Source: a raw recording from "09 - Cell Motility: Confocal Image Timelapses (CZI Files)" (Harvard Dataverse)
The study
Live cells with a constitutive red reporter were imaged hourly in hydrogels (3D culture inferred) under three conditions: Control, Stiff and CondMed (inferred: untreated, gel stiffening, conditioned medium). Each had three gels and three fields per gel, in four sessions. Species, cell type and gel composition are not stated.

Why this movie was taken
It is one control field in a collection made for cell tracking, not chosen for any event. One 639 µm field is shown twice. Left, grey: red reporter, maximum projection of 27 confocal planes (nominal step 5.67 µm). Right: the same signal in red over brightfield (middle plane only), used to track gel drift. 10x/0.30; 1.07 µm/pixel; 9 frames, 1 h apart, over 8 h; file clocks suggest about 2 h later than labelled, and hour 0 is undefined. Contrast is fixed; the brightest parts saturate. Drift is uncorrected: whole-field motion is gel or stage drift, and cells may brighten or fade by changing depth. Projection hides depth. Brightfield includes objects outside the imaged depth, so absence of red does not prove absence of reporter. Large round outlines are unidentified.

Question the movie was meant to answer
Do individual cells change position or shape over 8 h in a control hydrogel, once motion shared by the whole field is allowed for?

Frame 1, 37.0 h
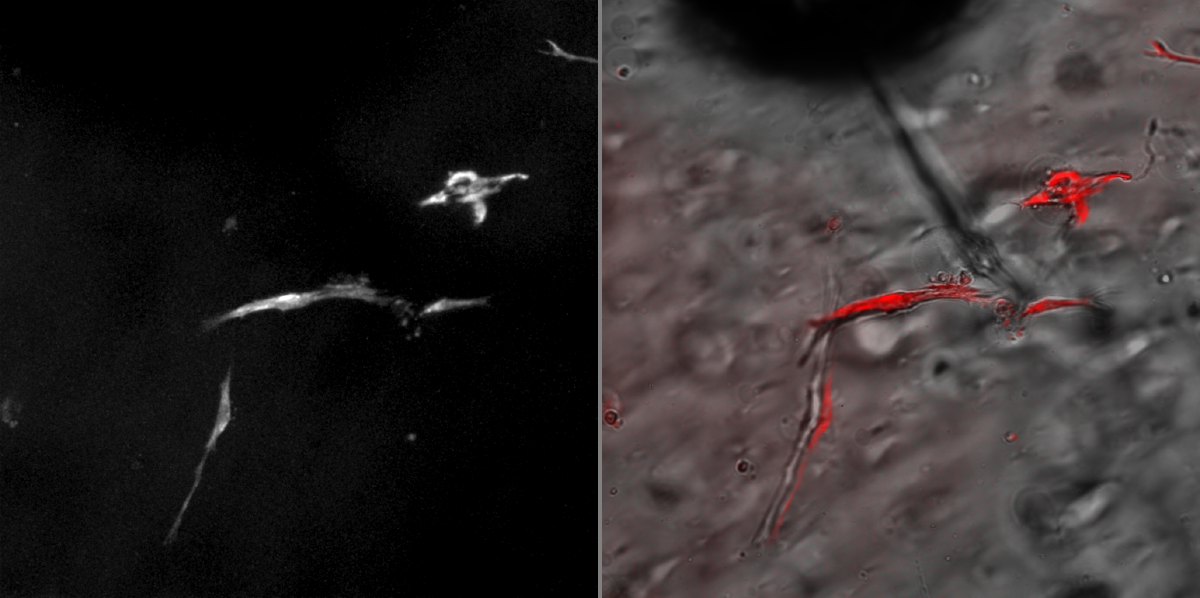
These are living, reporter-expressing cells held in a hydrogel, probably in three dimensions. Cells in such gels generally move by extending actin-driven protrusions, gripping the matrix if it offers adhesion sites, and contracting with myosin to pull the body forward; in tight meshes they must also degrade the matrix or squeeze through it. The reporter shows cell shape but not adhesion, force or proteolysis. Hourly imaging asks whether individual cells travel or remodel in an unstiffened control gel, beyond motion the whole field shares.

At 37 h the cells are already well spread, so the gel has permitted extension. One spindle cell spans roughly 200 µm, a second of similar length runs at a steep angle below it, and a compact cell nearby carries several arms, a shape suggesting protrusion in more than one direction. A shorter cell lies almost in line with the long spindle, separated by a cluster of small, partly reporter-positive round bodies. These could be blebs, shed fragments or remains of a dying cell. A strand from the large dark mass, with little or no reporter signal, ends near this gap; it may be a multicellular cord or matrix fibre, and contact is unproven in projection. One frame cannot show whether any cell is migrating.

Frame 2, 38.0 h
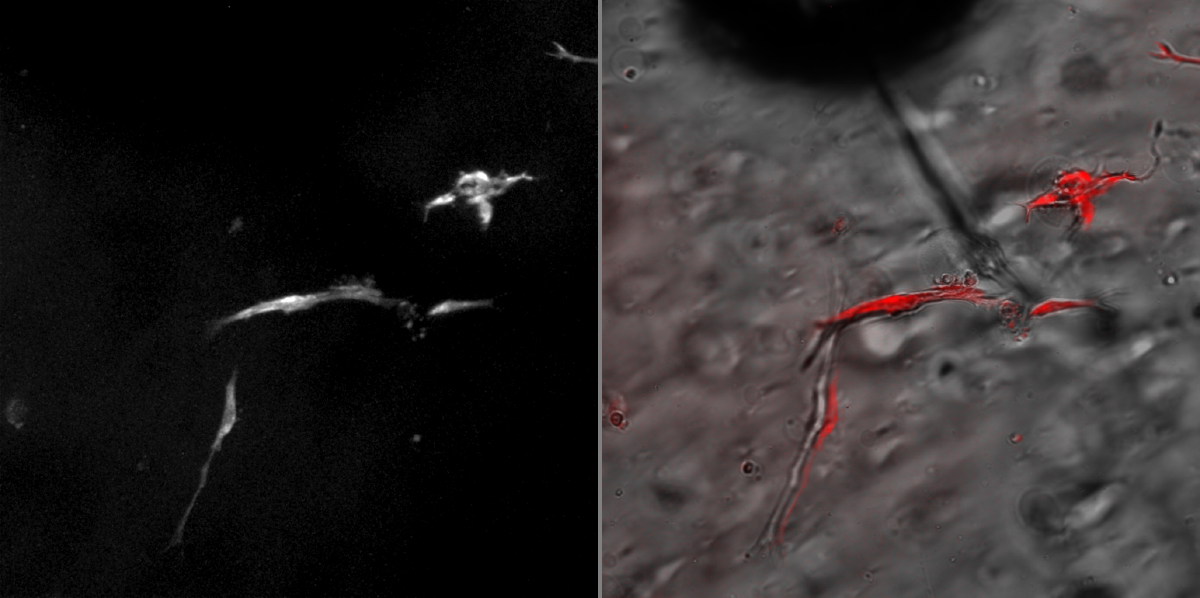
The compact, many-armed cell is shifting its body between arms that stay put. Over this hour the gel, its round outlines and all the cells move together by about 6 µm, which is drift. Beyond that, both margins of this cell's dense rounded body, and a granule on it in brightfield, move roughly 5-6 µm toward the right arm, while the tips of the left, right and stout lower arms nearly keep their places in the gel. Unequal actomyosin pull between probably anchored arms would do this, though rolling of the body or redistribution of reporter could contribute. The right arm has also gained fine spikes along its upper side, and the left tip now bears a downward prong about 15 µm long, which fits local actin-driven probing, unless a small depth change brought thin processes into view.

Both long spindle cells and the shorter cell keep their length and bend, so they show no net migration; slow or balanced traction would look the same. The small round bodies also keep nearly the same arrangement. A dynamic bleb cycles in about a minute (PMC4632591), so this persistence makes shed fragments or cell remains more likely, without settling it.

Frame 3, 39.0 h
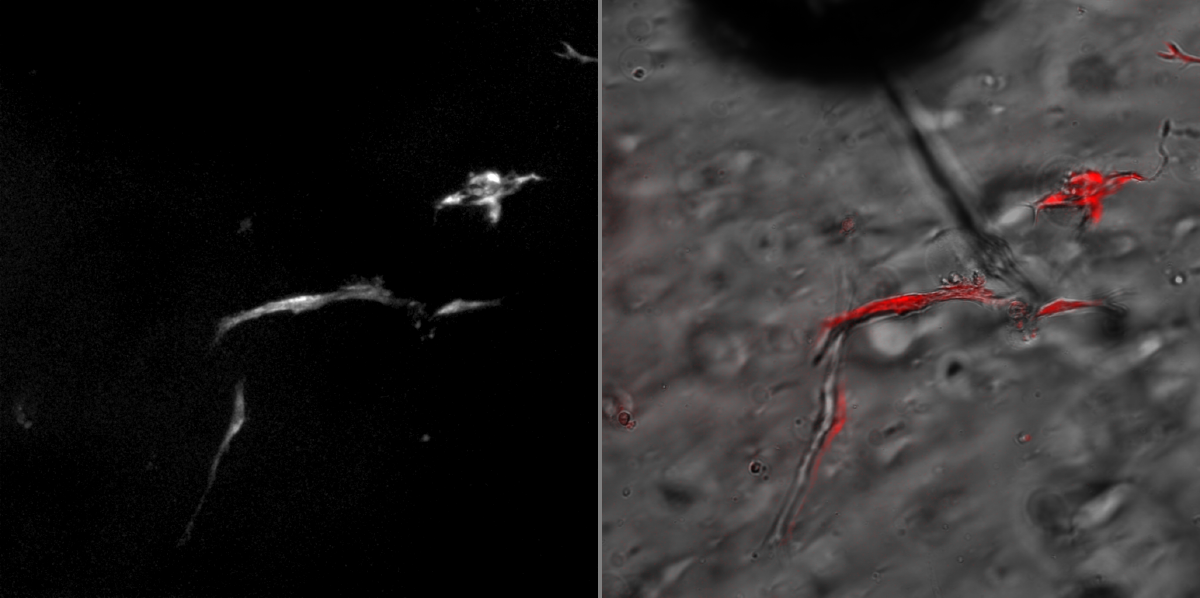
Most cells are holding their places in the gel while still adjusting their ends. Gel and cells shifted together by about 8 µm; with that removed, the spindles and the shorter cell do not travel. The compact cell's body margins creep a further 4-5 µm toward its right arm, but a granule on the body hardly follows, so this hour is more reshaping than transport. Its stout lower arm dims and its reporter tip draws back about 5 µm, perhaps the start of withdrawal, although faint signals dim generally. Its left prong persists in brightfield with less reporter, so it looks like a retained thin process.

The long spindle cell's reporter now bends down at its outer end, reaching roughly 10 µm further along a process already present in brightfield. Cytoplasm may be filling that process, and this end brightens while other signals fade, but a small tilt or depth change could also reveal it. The steep spindle loses reporter at its upper end; because other faint signals also dim, retraction is not established.

The round bodies beside the spindle keep their arrangement for another hour, further weakening the case for active blebbing.

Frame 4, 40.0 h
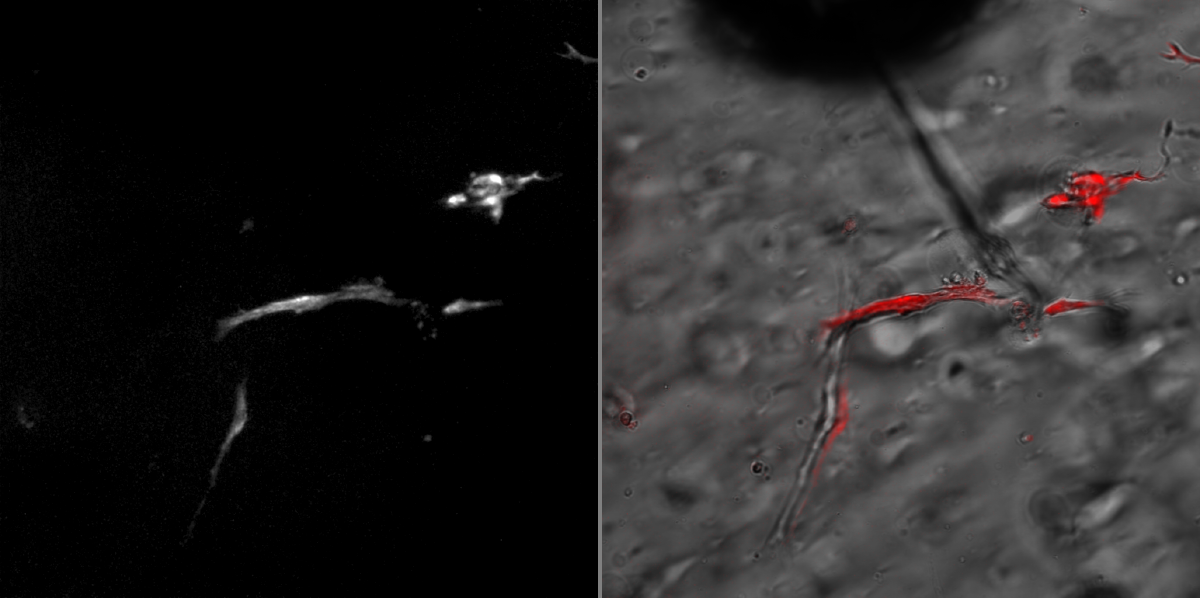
The compact cell appears to be withdrawing its left and lower arms while filling its right one. Drift was about 2 µm this hour. The left arm's forked tip and prong disappear from both reporter and brightfield, its reporter edge draws back roughly 5-7 µm, and the stump is blunter, with its reporter concentrated. The stout lower arm narrows in both channels and loses about a third of its reporter while the body keeps nearly all of its own, so general dimming does not explain it. Loss of distal attachments followed by actomyosin contraction, with cytoplasm drawn inward, would fit both. On the opposite side, reporter reaches 10 µm or more further along a process already visible in brightfield. This could be early polarization, but the body moves only 1-2 µm.

The shorter cell also draws its end by the round bodies back by about 6 µm while its far end holds, so it has shortened rather than translated.

The long spindle's down-bent reporter tip recedes by about 5 µm but still reaches further than at 38 h. The brightfield process has blurred, which defocus could explain, so commitment to that direction is neither supported nor excluded. The steep spindle holds its place.

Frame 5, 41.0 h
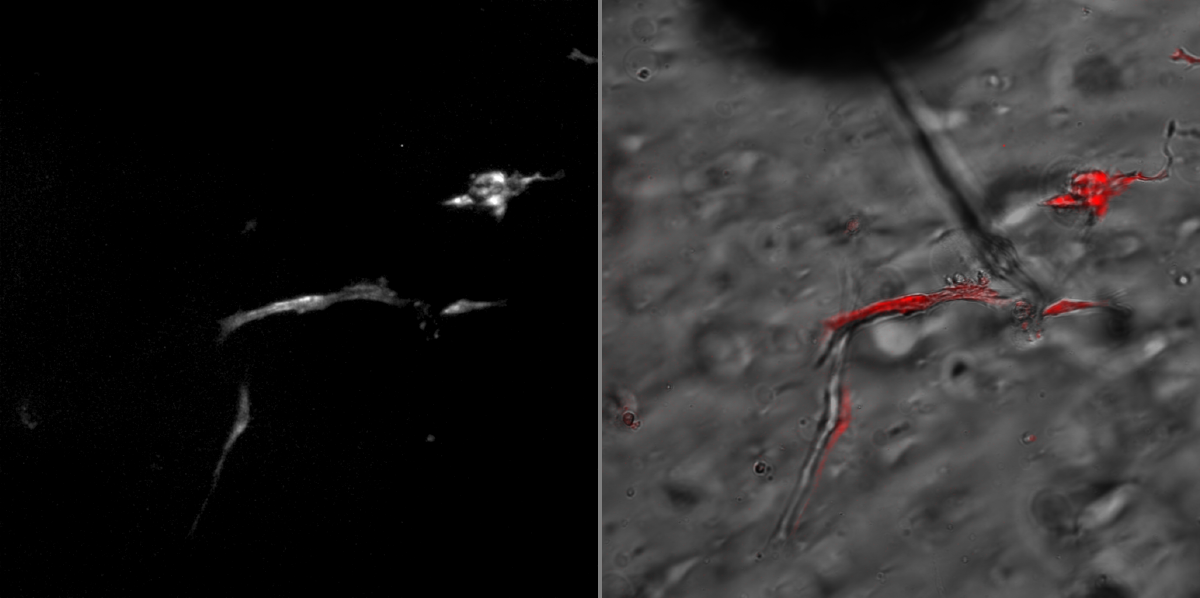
The cells' ends appear to be cycling rather than leading a move. Shared drift was about 3 µm. Beyond that, the compact cell's left arm, blunt an hour ago, tapers to a point again, its reporter edge reaching only about 2-3 µm outward. The right arm barely advances. This suggests renewed actin-driven protrusion after contraction, and weakens my suggestion of early polarization to the right; tilt could contribute. Its lower arm keeps withdrawing: the tip shortens by about 5 µm in the reporter and narrows, losing almost another third of its signal while the body's hardly changes.

At the field edge, another cell pulls in both prongs of its forked tip by about 8 µm, in brightfield as well as reporter, so this is not just dimming. Retraction of both branches or tilting of the fork would fit.

The shorter cell pushes its end back toward the round bodies by about 4-5 µm, recovering most of its earlier shortening without shifting its body, near the measurement limit.

The long spindle's down-bent process is sharp again in brightfield, so the process has persisted, with little change in reporter reach. The steep spindle's faint lower reporter tip shortens, but its brightfield process remains, so retraction is unproven.

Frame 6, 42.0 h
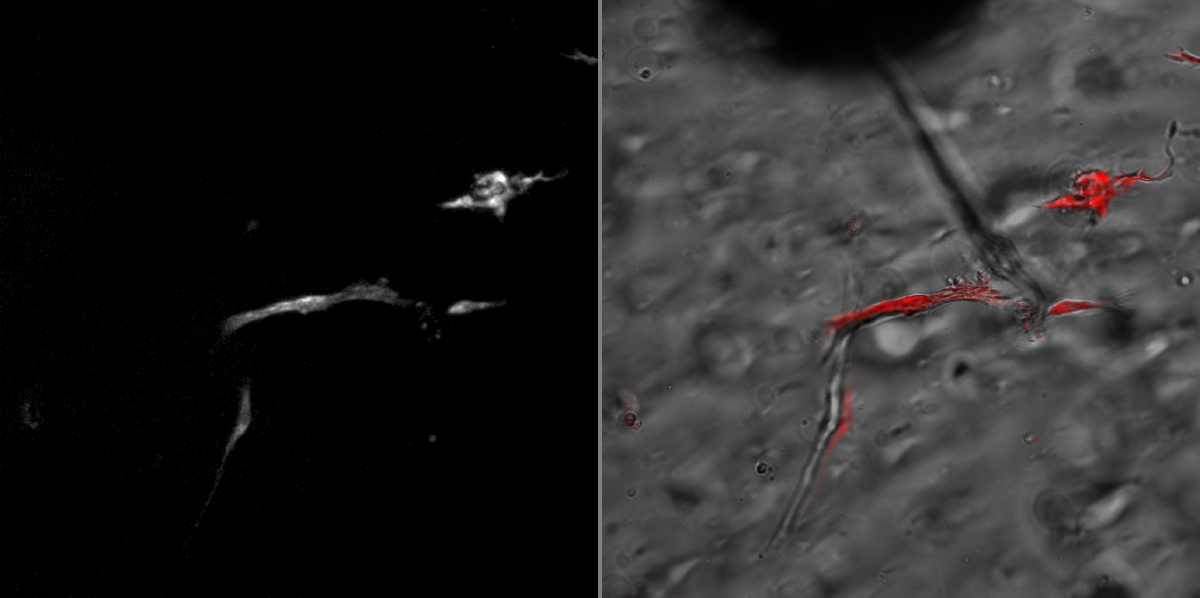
The cells are still remodelling at their ends without relocating. Shared drift was about 2 µm. Allowing for that, the compact cell keeps its left arm tapered and extends its reporter edge by about 3-5 µm, with a hair-thin process in brightfield reaching roughly 5-10 µm ahead and carrying little reporter. This fits renewed actin-driven probing, in which a thin protrusion leads and bulk cytoplasm may or may not follow. The right arm's side spikes are also more distinct, and the body's reporter has redistributed, leaving darker patches. The lower arm thins further and loses about a fifth of its reporter, more than the body, continuing its slow withdrawal. With left and right arms both active, neither direction dominates, so polarization between them is still unsupported, though a change in tilt or depth could contribute.

The shorter cell draws its end back from the round bodies by about 4-5 µm, undoing most of last hour's advance while its far end holds. Repeated reversal suggests alternating protrusion and contraction around a fixed attachment, but each step is near the measurement limit.

The field-edge cell's fork stays short. Neither long spindle changes beyond slight dimming of its faint tips, and the round bodies keep their arrangement.

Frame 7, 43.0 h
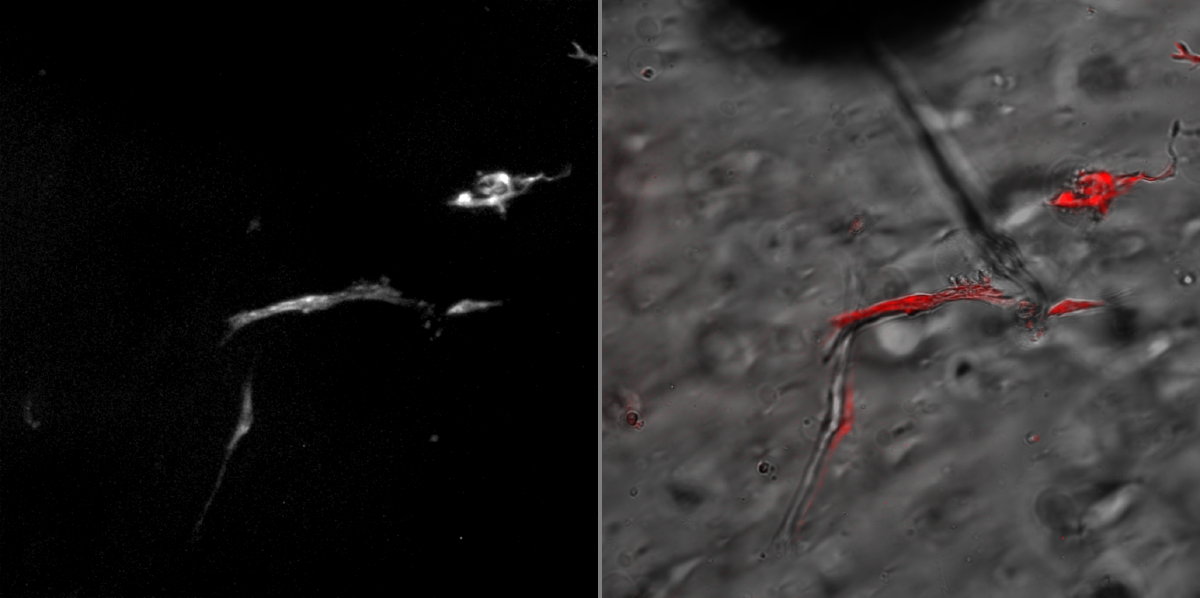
The compact cell appears to have switched its left arm from probing back to contraction. Shared drift was about 2-3 µm; beyond that, the left reporter tip draws back roughly 4-5 µm, the hair-thin process ahead of it is gone from brightfield, and a bright pool re-forms in the blunted arm, as at 40 h. Actomyosin contraction pulling cytoplasm inward would explain this, although tilt could contribute. The lower arm is now only a thin spike: its reporter falls by almost half while the body brightens, so this is genuine loss from the arm rather than dimming. The right arm's kinked process fills more strongly but reaches only about 2 µm further. This still looks like redistribution among arms rather than travel.

The shorter cell nudges its near end about 3-4 µm back toward the round bodies while reporter recedes roughly 6 µm from its far tip. If that is not dimming in a thin tip, the far end is less fixed than I suggested.

At the field edge, the other cell's fork re-extends both prongs, the upper by about 8-9 µm, regaining the shape it had before shortening at 41 h, so the branches are a restored feature, not newly made.

The long spindle stays in place, though faint reporter reaches about 8 µm further down its bent end again. The steep spindle's tips are little changed.

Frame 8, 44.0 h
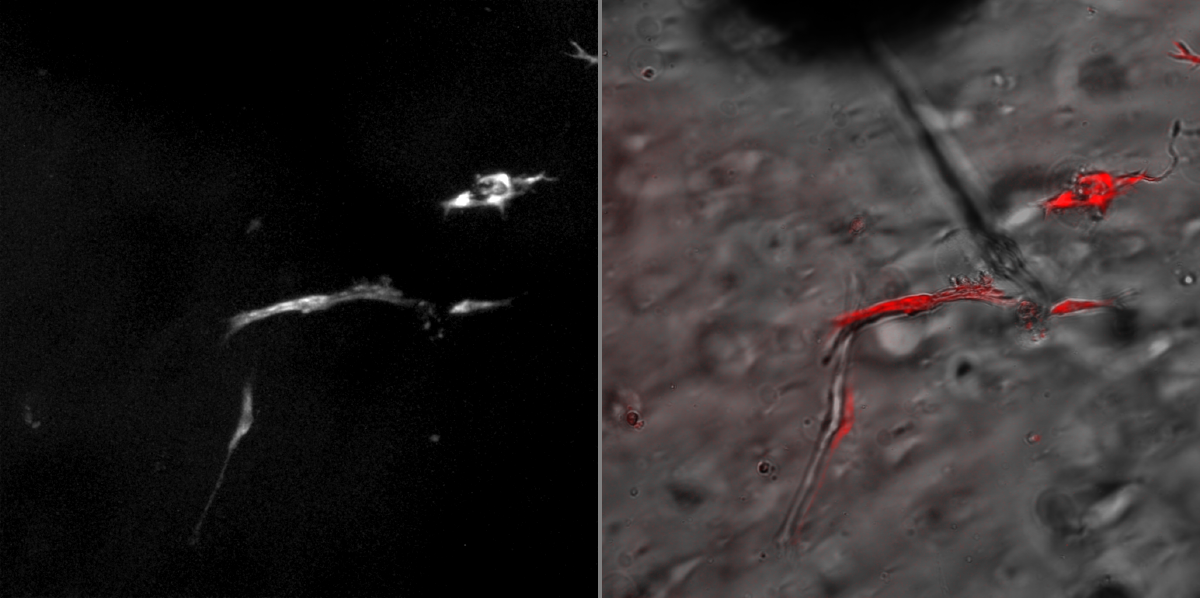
The compact cell now seems to reverse its arms, pushing out on the left while drawing cytoplasm back from the right. There is almost no shared drift, so these changes are local. The blunted left arm sharpens, its reporter tip advances roughly 7-8 µm and a short downward prong reappears, while reporter recedes about 13-15 µm along the right arm's kinked process. That process remains in brightfield, so cytoplasm has probably withdrawn from a retained extension rather than the whole arm detaching. The lower spike loses more reporter too. The body and left arm brighten, making general dimming unlikely, though tilt could contribute. Since the body stays put, this reads as shape change without migration.

The shorter cell extends its far tip by about 10 µm, more than regaining last hour's loss, while its near end draws back only about 2 µm. A separate faint speck lies more than 10 µm beyond the tip and could mark a thin process. This is its clearest extension so far and supports the doubt that the far end is fixed, although depth or the brighter signal could reveal a thin tip.

The fork at the field edge persists. Both long spindles and the round bodies hold their places.

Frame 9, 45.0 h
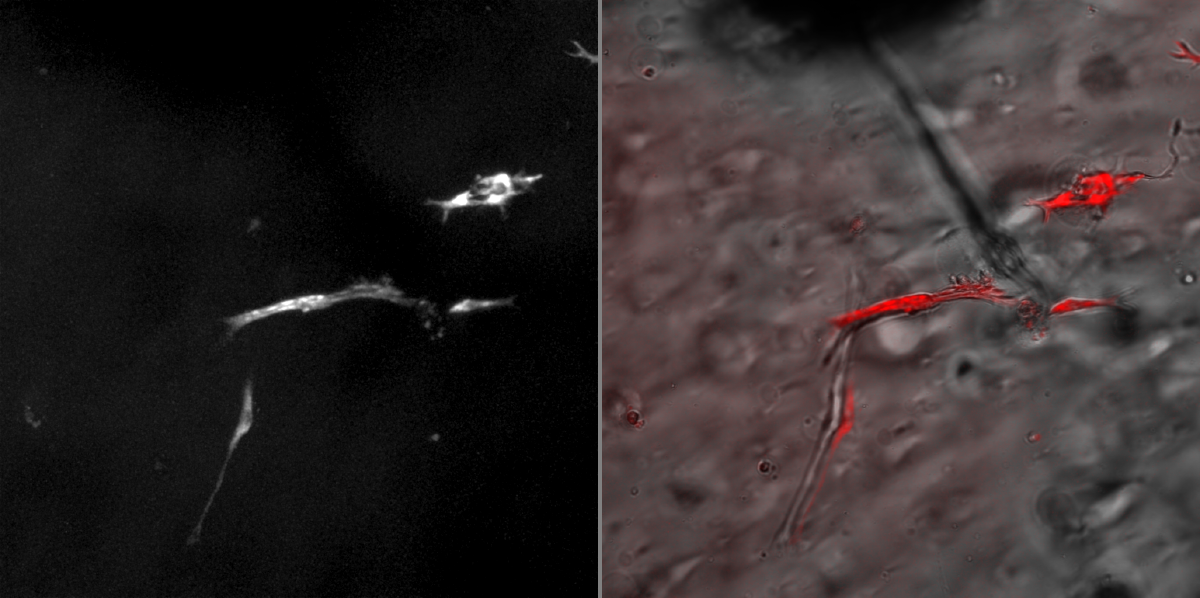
The compact cell has pushed its left arm further while withdrawing cytoplasm from its right, keeping this bias over two successive hours. Shared drift was about 1 µm. Beyond that, the left tip advances roughly 15-18 µm and forks, with its downward prong lengthening by almost 10 µm, much like the tip seen at 38 h. Reporter recedes another 10-15 µm along the right arm, although the kinked process remains in brightfield. The lower arm stays a faint spike, so the left arm is now the cell's main extension. Actin-driven extension on one side and cytoplasmic withdrawal on the others could mark early polarization, but the body stays put, and tilt remains possible. All cells are brighter this hour, so dimming cannot explain the right arm's loss, though brightness may exaggerate the left tip.

The shorter cell keeps the far tip it extended an hour ago, which now spreads into a small fork. Its apparent further gain of about 3 µm may be only the brighter signal, and the faint speck beyond is no longer distinguishable from the background.

The long spindles, the fork at the field edge and the round bodies hold their places. Over these 8 h, the cells visibly remodel their ends without clear migration; the largest body movement is the compact cell's early shift of about 5-10 µm.

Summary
The reporter-expressing cells stay spread in the gel and remodel their ends without clearly travelling. Actin-driven protrusion, attachment and myosin contraction are the likely machinery, but none was labelled.

The compact cell is the most active. Its body shifts about 5-10 µm toward its right arm between 37 and 40 h, then holds. Its stout lower arm withdraws steadily, clearly from 40 h: it narrows, is a stub by 41-42 h and a thin spike from 43 h, falling from roughly 12% to 1% of the cell's reporter. Its left arm blunts at 40 h, re-extends at 41-42 h, blunts again at 43 h, then advances, fills and forks by 45 h. Reporter occupies the right arm's kinked process most clearly from 40 to 43 h and recedes at 44-45 h, although the process remains in brightfield.

A cell at the field edge, forked from the start, shortens both prongs by about 8 µm at 41-42 h and re-extends at 43 h. The shorter cell moves its ends back and forth, with its clearest extension at 44 h, kept at 45 h, yet finishes near its starting length and place. Both long spindles hold position. The steep one's faint tips fade and return with overall brightness, so retraction is not shown. The round bodies keep their arrangement, so they are probably not active blebs.

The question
The movie answers this largely for shape and partly for position. Shape change is clear in the compact cell: compare 37 h (stout lower arm), 41 and 43 h (arm reduced, left arm pointed then blunt) and 45 h (left arm forked). The field-edge fork also changes in both channels. The shorter cell changes mostly near the measurement limit.

No cell clearly relocates. From 37 to 45 h, the gel drifts about 24 µm, mostly before 43 h; the spindles, shorter cell and round bodies stay within about 3 µm of it. The compact cell's early body shift is real in outline but could be rolling as much as transport. Motion in depth is untested and few cells are visible. All signals dim until about 42 h and brighten by 45 h, as in two other control fields of this gel, so faint tips are unreliable. The lower arm's loss and the kinked process's filling and emptying do not follow that course.

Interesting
1. The compact cell's kinked, beaded process persists in brightfield while reporter enters and leaves, filled in dim frames and empty at 45 h when signals are bright. It may be a retained extension that cytoplasm refills, or another cell's process or a matrix track. Confidence is moderate to high for persistence, low for identity. A membrane label with confocal stacks every few minutes would test this.

2. A long brightfield strand runs beside the steep spindle, slightly offset, and reaches the long spindle's outer end. It could be a reporter-poor cell, a matrix track or part of the spindle out of focus. The "down-bent process" I assigned to the long spindle may belong to it. Confidence is low. Nuclear, membrane and matrix labels in three dimensions would separate these.

3. Partly reporter-positive round bodies sit between the long spindle and the nearly aligned shorter cell for all 8 h. They could be remains of a dead cell, or fragments from a broken extension or neighbour. Confidence is moderate that they are stable, low on origin. Earlier imaging plus viability, annexin V and caspase labels would help.

